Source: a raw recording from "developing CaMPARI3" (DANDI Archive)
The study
CaMPARI is a fluorescent calcium sensor that violet light converts permanently from green to red while calcium is high. It also dims reversibly on binding calcium, so its sign is opposite to GCaMP. The authors expressed CaMPARI1 and candidate variants in mice with viral vectors and compared them by two-photon imaging of visual cortex.

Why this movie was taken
It is one of many recordings testing variants, here CaMPARI1 variant 9, delivered by retro-orbital PHP.N-capsid virus to living mouse phpV9-3 (P60). Visual cortex, 140 µm deep by the recording's name, 950 nm excitation, during visual stimulation of unrecorded type and timing. Left: fluorescence. Right: same area, dimming below each pixel's 85th percentile in the clip, in noise units (1 black, 15 white), so a calcium rise would appear bright. 150 frames, 0-59.6 s, each averaging 12 raw frames (about 0.4 s), smoothed in time and space; a 172x172 px crop of 512x512, enlarged 2-fold. Crop and excerpt were chosen using the authors' traces, not at random. Scale not recorded. No motion or bleaching correction; faint flickering mottle is noise, and movement, bleaching, stray light or vessel shadows can also show.

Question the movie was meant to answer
Does this variant's fluorescence change during visual stimulation, and if so, where and when?

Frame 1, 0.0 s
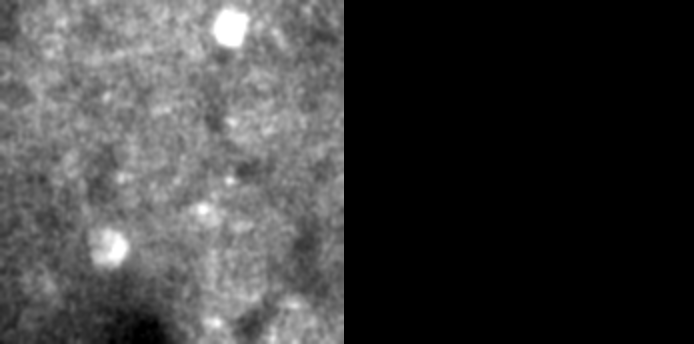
This is living mouse visual cortex about 140 µm down, probably near the top of layer 2/3, where cell bodies sit in neuropil, a dense felt of dendrites, axons and glial processes. When visual input drives a neuron to spike, voltage-gated channels admit calcium, and synaptic receptors can add more in dendrites. Calcium binding to the sensor's calmodulin dims CaMPARI reversibly, so an active cell should darken, then recover as pumps and exchangers clear the calcium. The recording tests whether variant 9 reports this during visual stimulation; permanent violet-driven conversion is a separate readout, not seen here.

The virus has produced uneven expression: two compact somata are very bright, fainter rounded cells barely stand out, and diffuse neuropil signal fills the space between. The brightest soma probably carries more sensor, since brightness alone cannot rank calcium between cells. Its saturated display would also hide modest dimming in the fluorescence view. Dark patches are probably vessels or their shadows, or unlabelled cells.

No calcium rise is detectable yet: the dimming map is blank, including the close-up, so fluorescence everywhere lies near or above its reference level. That fits low resting calcium, but sensor not yet bleached would look the same at the start.

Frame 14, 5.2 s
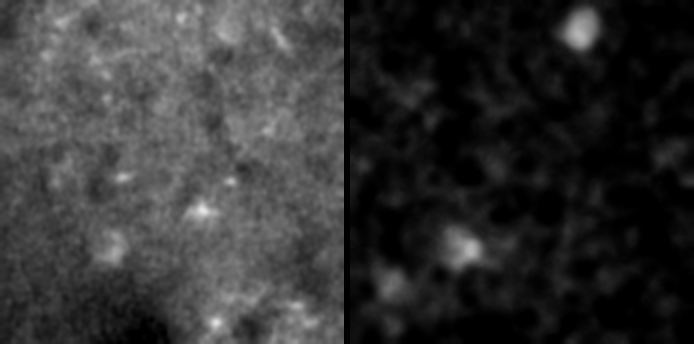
The upper soma dims abruptly between 3.6 and 5.2 s, losing about two-thirds of its brightness above the surrounding neuropil, as expected if spiking loads the neuron with calcium and shifts variant 9 to its dim, calcium-bound state. The lower soma follows another course: it fades from about 1.2 s and has lost over 40% of its excess by 3.2 s, before the upper cell's clear drop.

Part of this early fading is shared, because neuropil fluorescence falls about 8% in the first 3 s. Rapid bleaching, or sensor settling under the newly started laser, probably contributes. The neuropil then steps down by a further 9% from about 4.0 s, together with the upper soma, which fits broad synaptic drive reaching fine processes and cell alike.

The small central bright spot keeps its contrast through that step, so a simple loss of light fits poorly. The tissue does not shift sideways; a small focus change remains possible. A faint rounded profile near the lower soma also fades into its surroundings and may be a third, weakly labelled cell.

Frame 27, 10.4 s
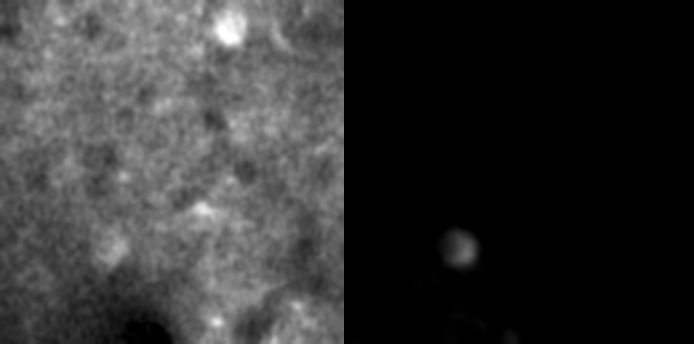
Both neurons now recover, the upper well ahead of the lower, as expected if calcium entry eases, pumps and exchangers clear the ion, and variant 9 releases it and brightens. The upper soma bottoms out between about 5.6 and 7.2 s, turns upward by 8.0 s and stands as far above its neuropil at 10.4 s as before the drop. The lower soma dims further until about 7.2 s and by 10.4 s has recovered only partly. This stagger may reflect different spiking or clearance. Slow calcium unbinding probably shapes recovery too: purified CaMPARI1 releases calcium at about 0.29 per second, a half-time near 2.4 s (PMC6202339), though variant 9 may differ.

Reversal rules out bleaching or permanent photoconversion as the main cause of this dip. From 5.6 to 7.2 s the lower soma is still falling while the upper has levelled and the neuropil is already brightening, which a shared change in light cannot produce. The neuropil recovers most of its second step, so it took part in the same episode.

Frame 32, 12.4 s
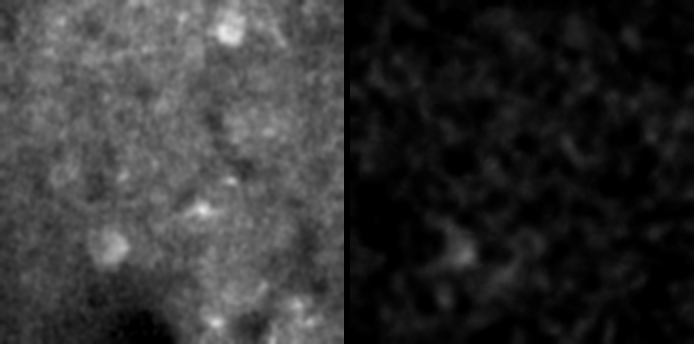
The lower neuron goes on recovering until about 12.0 s, as expected if its calcium load falls and variant 9 returns to its bright, calcium-free state. The wedge in its dimming signal need not mean movement: it lies on the side of the soma that is always brighter, and both halves have lost and regained nearly the same fraction of their fluorescence. More sensor on that side gives a larger absolute change there.

A second episode then begins. Neuropil dims from about 11.6-12.0 s and has lost roughly 8% of its fluorescence by 12.4 s. The upper soma drops with it and faster, losing about a quarter of its brightness above the neuropil between 12.0 and 12.4 s, so it is already responding although it hardly shows in the dimming map. Broad synaptic drive that also makes this neuron spike would raise calcium in fine processes and soma almost together. It comes about 8 s after the first such step near 4 s.

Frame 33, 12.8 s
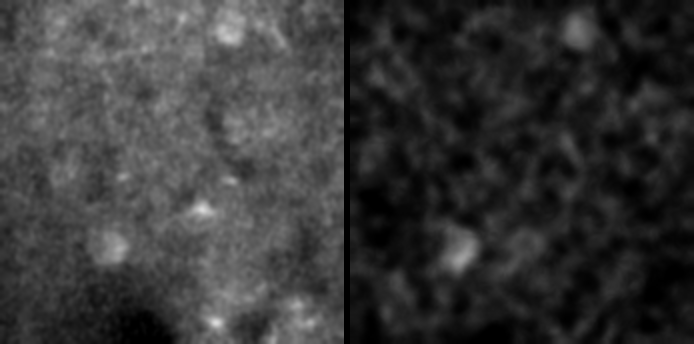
Both bright neurons dim further, as expected if a shared input drives spiking and calcium shifts variant 9 toward its dim state. The upper soma leads: by 12.8 s its brightness above the neuropil is about half its level at 11.6 s, and it now stands out as a compact, cell-sized signal. The lower soma has lost about 15% of its excess, with the wedge strengthening on its brighter side. A faint ring beside it may be another cell with sensor mainly in cytoplasm around the nucleus, but it barely exceeds the mottle.

The neuropil reaches about 10% below its level at 11 s, so network-wide synaptic activity could be engaging cells and fine processes together. A light loss fits poorly, because the central bright spot keeps its contrast while its surroundings dim. Sideways movement is negligible. The thin process near the upper soma does not gain contrast as that soma fades, so this episode gives no sign that one is moving into focus as the other leaves it.

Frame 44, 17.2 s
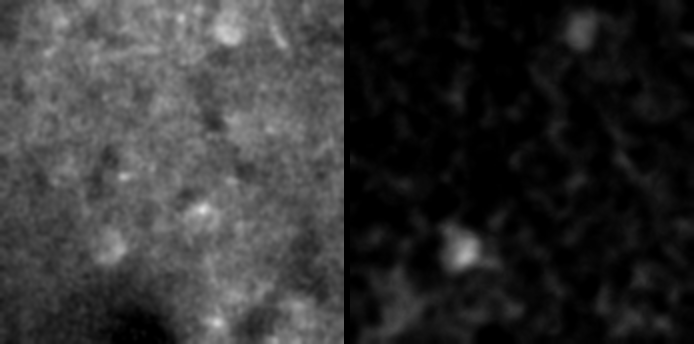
The second calcium-like episode reaches its maximum in both neurons at about 13.6 s, then eases slowly. Dimming built in about 1.5 s, but at 17.2 s the upper soma has regained only about 30% of the contrast it lost, and the lower rather less. After the first episode the upper soma recovered fully in about 3 s, so the sensor can brighten faster than this. Continuing calcium entry or slow clearance probably holds the present tail, along with unbinding.

The neuropil follows a similar course: it is lowest near 13 s and still only about one-third recovered at 17.2 s, although little of this passes the threshold of the dimming map. Fine processes and cells therefore share the prolonged phase, as expected during several seconds of continued synaptic input.

A patch next to the large dark area dims with them. It overlies the faint rounded profile that faded in the first episode, so it may be a third, weakly labelled or out-of-focus neuron, although its shape is poorly resolved.

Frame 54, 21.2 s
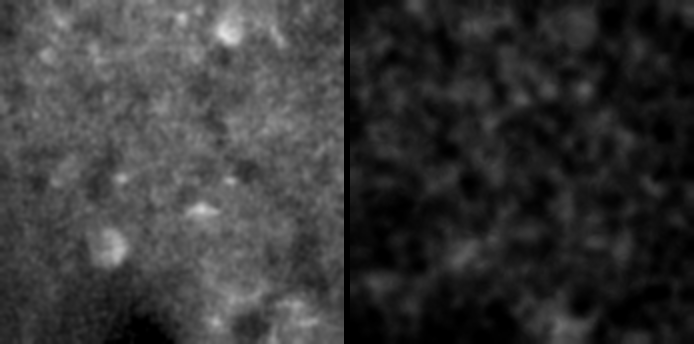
Both neurons complete most of their recovery from the second episode, as expected if calcium returns toward rest and variant 9 releases its last bound calcium. The return quickens after 18 s: the upper soma is back to about 90% of its earlier contrast by 19.2 s, and the lower has fully recovered by 19.2-19.6 s. The slow tail was therefore reversible.

A third episode starts at about 20 s, in cells and neuropil together. By 21.2 s the upper soma has lost more than a quarter of its brightness above the neuropil and the lower about 15%, while the neuropil itself is down about 6%. The somata scarcely stand out in the dimming map because the surrounding field dims too. The central bright spot keeps nearly all its contrast, so a simple light loss is unlikely to explain this. Steps near 4, 12 and 20 s are 8 s apart, which suggests a repeating drive, perhaps the visual stimulus. The thin process also loses contrast, which could be calcium in that neurite or a slight focus change.

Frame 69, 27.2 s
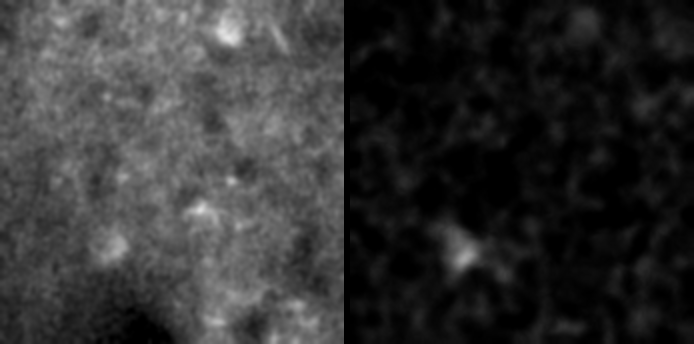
Both neurons pass through the third calcium-like episode with different time courses, as expected if their spiking or calcium clearance differs. The upper soma continues to dim in two stages, with a slight recovery near 23.6 s, and is lowest at about 24.4-24.8 s. By 27.2 s it has regained about three-quarters of its contrast at 19 s. The lower soma fades more slowly, is lowest near 26.0-26.4 s and is only starting to recover. As in the first episode, the lower cell outlasts the upper, so a shared light change cannot explain both.

The neuropil does not clear as the somata dim: it stays near its low level until about 25 s and then brightens gradually. Fine processes and somata therefore remain engaged together for roughly 4-5 s after the onset at 20 s, consistent with sustained input rather than a brief neuropil signal that precedes the cells.

The lower signal changes outline but stays strongest over the soma's brighter side, and the tissue shows no sideways shift, so movement need not explain the shape.

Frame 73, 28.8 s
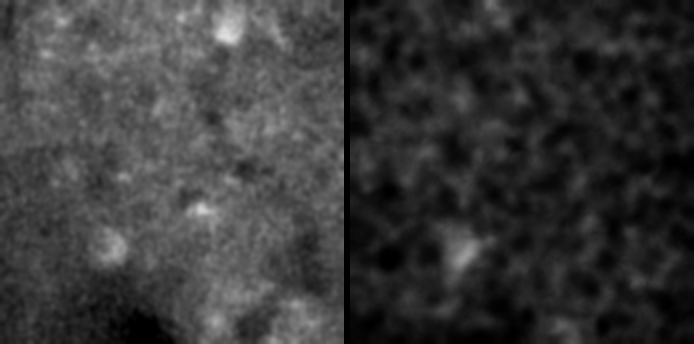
The lower neuron recovers slightly from its third calcium-like episode until 28.0 s, as expected if calcium is being cleared and variant 9 is slowly releasing it, then loses that small gain. The upper soma stays fairly bright and changes little, though both cells remain below their contrast at 19 s, so some calcium may persist.

Neuropil dimming begins again at about 28.0 s and reaches about 4% by 28.8 s. Steps near 4, 12, 20 and 28 s now make a regular 8 s rhythm. In related CaMPARI recordings, gratings drifted for 4 s and were followed by 4 or 8 s of gray (PMC9871923), so a repeating visual stimulus that drives many fine processes is a natural reading, although its timing is not recorded here. This time the neuropil moves before the somata. Synaptic input may therefore be arriving without yet producing much spiking in these two cells.

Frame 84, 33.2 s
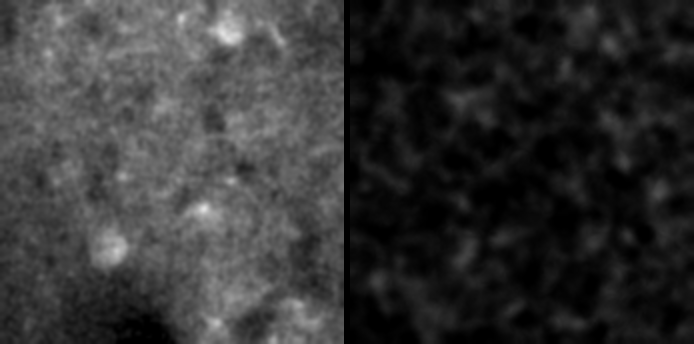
Both neurons go through a fourth calcium-like episode and recover, as expected if renewed spiking loads them with calcium that is then cleared. The lower soma leads, fading from about 29 s; the upper follows from 29.6-30.0 s and then loses more, over 40% of its brightness above the neuropil against about 30% in the lower cell. Both are lowest near 31 s. By 33.2 s they are close to their levels just before the episode, though the upper soma is still only about three-quarters as prominent as at 19 s, so calcium may not have returned fully to rest between episodes.

Most recovery takes about 2 s, so slow unbinding from variant 9 alone cannot explain the earlier 5-6 s tail. Residual spiking or slower calcium clearance probably prolonged it.

The neuropil dimmed about 1.5 s before the upper soma here, whereas at the earlier onsets they began almost together. That fits a shared input that recruits each cell at a variable delay. The central bright spot keeps its contrast, which argues against returning light as the main cause of recovery.

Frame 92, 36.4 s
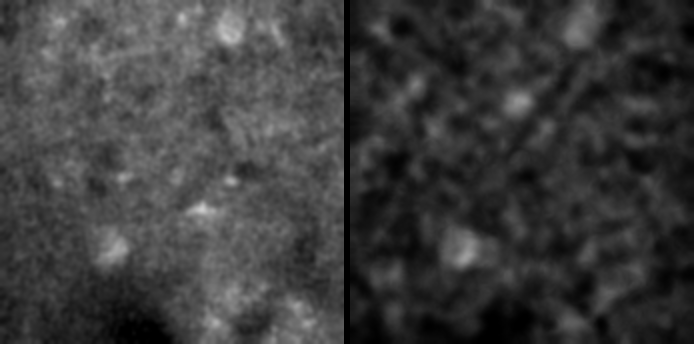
Both neurons enter a fifth calcium-like episode, probably because renewed spiking admits calcium faster than it is cleared and shifts variant 9 toward its dim state. The upper soma first dips briefly around 34 s and partly recovers. The lower then starts to fade by 35.2 s, and both dim between about 35.6 and 36.4 s. The neuropil joins over the same second, falling about 5%, so it does not lead this time. The onset again fits the 8 s rhythm, as a repeating stimulus would predict.

Both cells start from a partly dimmed level, so the further loss in the upper soma is small. Incomplete recovery between closely spaced responses could leave calcium, or calcium-bound sensor, to carry over.

A compact patch between the two somata also dims from 36.0 s, where faint fluorescence visible at 33.2 s is lost. It may be another weakly expressing neuron, but one appearance is not enough. The thin process loses contrast at this onset too, which could be calcium in a dendrite or axon, or a slight focus change.

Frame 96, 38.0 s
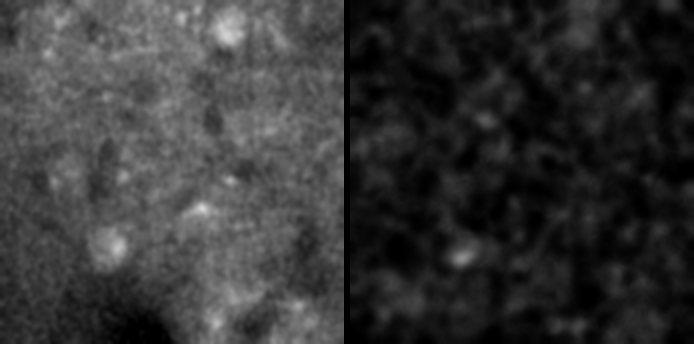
Both neurons pass the peak of their fifth calcium-like episode and recover, as expected if spiking eases and clearance lets variant 9 return to its bright, calcium-free state. Both somata are dimmest at about 36.8 s. By 38.0 s each has regained the contrast it had just before the episode. The neuropil brightens by about 4% over the same second, so cells and fine processes begin and end this response together.

The lower cell keeps a dimming signal after most of its surroundings clear, which a shared light change alone cannot explain. That remnant lies on the soma's brighter side, where more sensor makes a given fractional change larger, so it does not require movement.

The possible neuron between the two somata now looks doubtful: its compact signal stretches into an arc by 37.2 s, then leaves a small spot displaced from the original. A responding soma should fade in place, so noise or a small out-of-plane movement is likelier.

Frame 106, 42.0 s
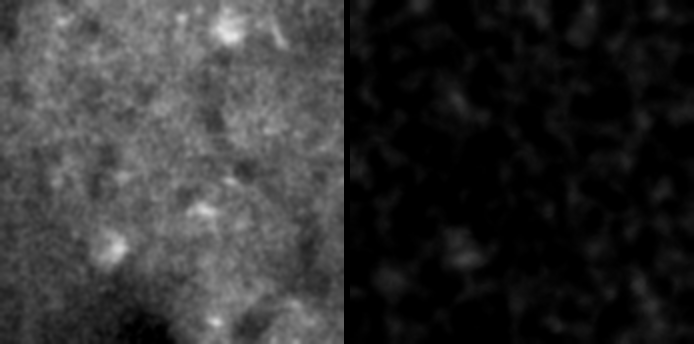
Both neurons go through a sixth calcium-like episode, as expected if a short burst of spiking loads them with calcium that is then cleared. Dimming returns from about 38.8-39.2 s. The upper soma is lowest near 40.4 s, having lost over a third of its brightness above the neuropil, and the lower near 40.8 s, having lost over a quarter. By 42.0 s the upper exceeds its pre-episode contrast and the lower has just regained it.

The neuropil falls by only about 2-3%, while the somata change far more, so this is one of the most cell-selective episodes and a shared light change is a poor explanation. It starts only about 3 s after the fifth, between steps of the 8 s rhythm, so somatic responses need not come once per cycle. A second burst within a stimulus, a response to its end, or spontaneous firing could each do this.

The lower signal forms a crescent because the brighter side dims more than the other. A local calcium difference or slight out-of-plane movement could sharpen it, although sideways movement is negligible.

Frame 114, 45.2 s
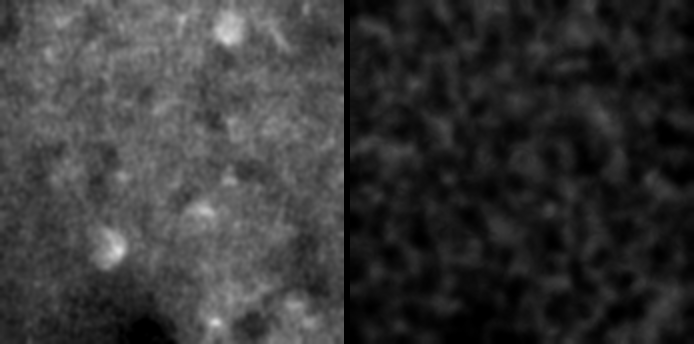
Both neurons recover from the sixth episode and then begin another. By 43.6-44.0 s each stands as clear of its neuropil as at about 19 s, as expected if calcium has returned close to baseline and variant 9 is mostly in its bright, calcium-free state. This lifts them out of the partly dimmed state of the preceding 20 s.

From about 44 s the upper soma dims again, losing roughly a quarter of its brightness above the neuropil by 45.2 s, while the lower loses only about 10%. The neuropil falls about 4% over the same second, again 8 s after the previous step. The dimming map hides the somatic part, because a weak signal now fills the field around it, but the fluorescence shows a loss in the upper cell that exceeds its surroundings. The central bright spot keeps its contrast, so a light loss cannot produce this. Repeated visual input that engages the upper neuron more than the lower is a reasonable reading.

A small streak of neuropil dimming at 42.0-42.4 s dissolves into the diffuse signal and is probably noise.

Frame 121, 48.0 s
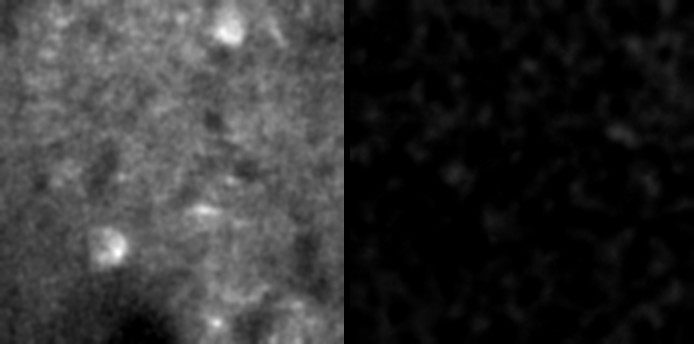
The upper neuron stays dimmed through a seventh calcium-like episode and then recovers, as expected if spiking holds its calcium up for a few seconds before clearance lets variant 9 brighten. From 45.6 to 47.2 s its brightness above the neuropil stays about 30% below the level at 43.6 s. It rises from 47.6 s and is nearly restored at 48.0 s. The lower soma had dimmed only slightly and by 48.0 s is brighter than before the episode.

The neuropil stays low over the same roughly 3 s and returns over the same second. Cells and fine processes therefore respond together, with the upper soma losing proportionally more than its surroundings. In the dimming map neither soma stands out from the diffuse signal, but that reflects the broad background and does not show that the cells were silent.

The lower cell's near-absence from this episode shows that the two neurons need not respond equally to a shared input. Different stimulus preferences could cause this, which the clip cannot test.

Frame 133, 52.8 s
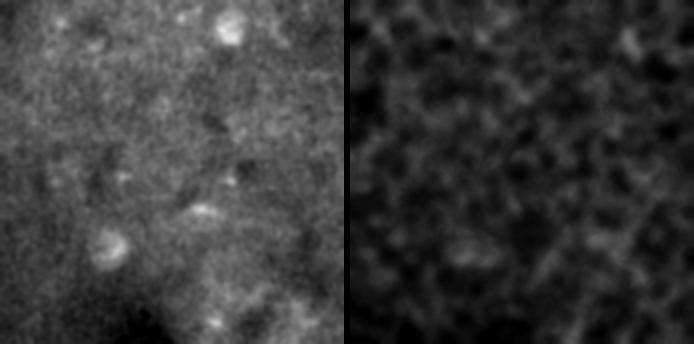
Both neurons recover further and then begin an eighth calcium-like episode. The upper soma climbs to its highest contrast since about 11 s by 51.6 s, with a small dip near 49.6 s. The lower is most prominent near 48.8 s and fades somewhat by 50.4 s. Variant 9 is then probably mostly calcium-free in the upper cell.

The next step follows close to the 8 s rhythm. Neuropil dims from about 51.2-52.0 s, the lower soma from 51.6 s and the upper from about 52.0-52.4 s. By 52.8 s each soma has lost about a quarter of its brightness above the neuropil, while the neuropil itself has fallen about 6%. Recurring synaptic input that raises calcium in fine processes and makes both cells spike fits this well. The dimming map shows the lower soma only as a weak patch and the upper hardly at all, because the whole field dims around them.

The thin process loses contrast, as at several earlier onsets. With the central spot steady, calcium in a dendrite or axon is at least as plausible as a focus shift.

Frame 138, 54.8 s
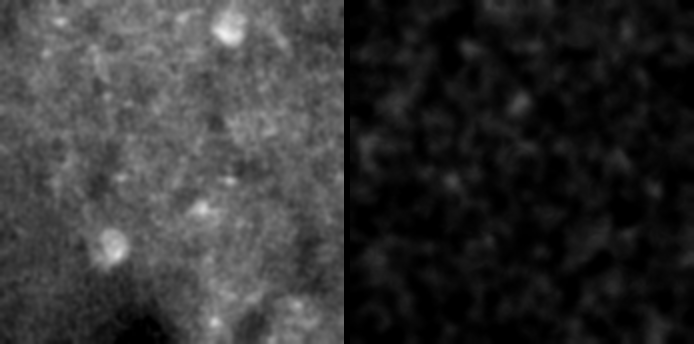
Both neurons pass the peak of their eighth calcium-like episode and start to recover, as expected if calcium entry eases and variant 9 gradually releases its calcium. The upper soma is lowest at 53.2-53.6 s, about a third less prominent than at 51.6 s, and has regained about one-third of that loss by 54.8 s. The lower soma is lowest near 53.2 s and has regained slightly more than half of its loss. Neuropil is also lowest near 53.2 s and brightens by about 3%.

The dimming map loses the lower soma by about 54.4 s and never separates the upper from the diffuse signal, yet the upper cell's fluorescence is still clearly reduced at 54.8 s while the neuropil is over half recovered. That lag fits slow calcium clearance and unbinding in the soma, and a shared change in light cannot produce it.

A small patch of neuropil between the two somata stays dim after its surroundings clear, where a faint profile seen at 52.8 s is lost. A weakly expressing neuron could do this, but noise or slight out-of-plane movement is as likely.

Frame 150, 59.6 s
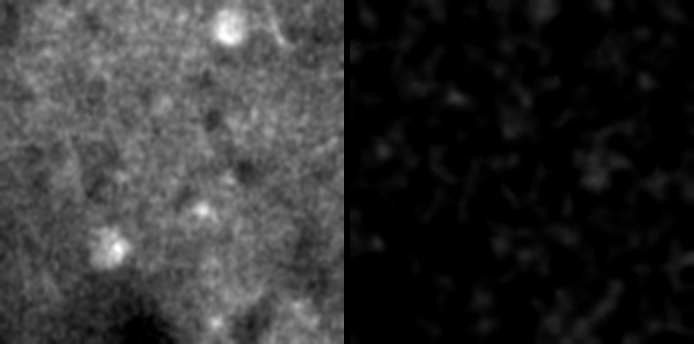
Both neurons recover from the eighth episode and end the clip bright, so calcium is probably low and variant 9 mostly in its calcium-free state. The upper soma regains its pre-episode contrast by about 57.2 s, dips slightly near 58.8 s and returns. The lower climbs steadily until about 57.6 s and then levels. The somatic return took about 4 s from the low point. The next step of the 8 s rhythm, due near 60 s, falls beyond the clip.

The neuropil ends about 14% below its level at 0.0 s, and both somata are also dimmer than at the start. Most of that loss came in the first seconds, since the upper soma's contrast now equals its level at about 11 s, so bleaching or settling at the start is likelier than progressive bleaching throughout.

Sideways movement stayed negligible. Variant 9 therefore probably reported repeated somatic calcium rises throughout the recording, most clearly in the upper neuron. Their regular timing suggests a stimulus, but without its record they cannot be assigned to particular stimuli.

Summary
Spiking admits calcium into cortical neurons. Calcium binding dims CaMPARI, and clearance lets it brighten again. After a field-wide fading in the first 3 s, two strongly labelled somata went through eight reversible dimming episodes. Neuropil stepped down near 4, 12, 20, 28, 36, 44 and 52 s, every 8 s, and each step came with or shortly before an episode in one or both somata. The upper soma was lowest at about 6-7, 13.6, 24.6, 31, 36.8, 40.4, 46 and 53.4 s. The sixth, at 39-42 s, fell between steps. The lower soma usually followed, but its responses were smaller, and it hardly joined the seventh. Between about 22 and 42 s the upper soma, and for much of that time the lower, stayed partly dimmed between episodes.

At the seven steps the upper soma lost on average about 32% of its brightness above the neuropil and the lower about 15%, while a small bright spot between them changed by only about 1%. Neuropil and somata ended dimmer than at 0.0 s, mostly through the early loss.

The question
Largely answered. Fluorescence does change, repeatedly and throughout the clip: the upper soma is dim at 5.2, 13.6, 24.8, 40.8, 46 and 53.2 s and bright at 10.4, 19.2, 43.6, 51.6 and 57.6 s. The somatic episodes after 43 s are plain in the fluorescence but merge with the background in the dimming map. The upper soma gives the strongest evidence. The lower is convincing in several episodes, and its wedge-shaped signal mostly follows its brighter side. A faint third profile beside the lower soma also dims at the steps and may be another neuron. Sideways movement is negligible, and the steady central spot argues against a light change; a small focus change is not excluded.

The 8 s timing fits gratings shown for 4 s with 4 s of gray, as in related work (PMC9871923). Two other recordings that start at their own first frame, one from this mouse and one from another mouse with a different variant, have neuropil dips at most of the same times. That makes a stimulus-locked response likely, but the stimulus record is needed to confirm it.

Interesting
1. Neuropil dims by several percent every 8 s, together with the upper soma or up to about 1.5 s before it. Synaptic calcium in fine processes, driven by the stimulus, is the likeliest cause (moderate confidence). Aligning to stimulus times, and repeating with a calcium-insensitive marker and a blank screen, would test it.

2. The two somata share most onsets but differ in size and duration: the lower outlasts the upper in the first and third episodes and barely responds in the seventh. They may share input but differ in stimulus preference, spiking or clearance (moderate confidence in the difference, low in the cause). Sorting responses by grating direction, with targeted electrical recording, would separate these.

3. The upper soma recovered in about 3 s after the first episode but took over 5 s after the second. Purified CaMPARI1 releases calcium with a half-time near 2.4 s (PMC6202339), so unbinding contributes, but unequal tails suggest that calcium itself stayed raised for different times (moderate confidence). Measuring variant 9's unbinding rate, and recording spikes during imaging, would test this.

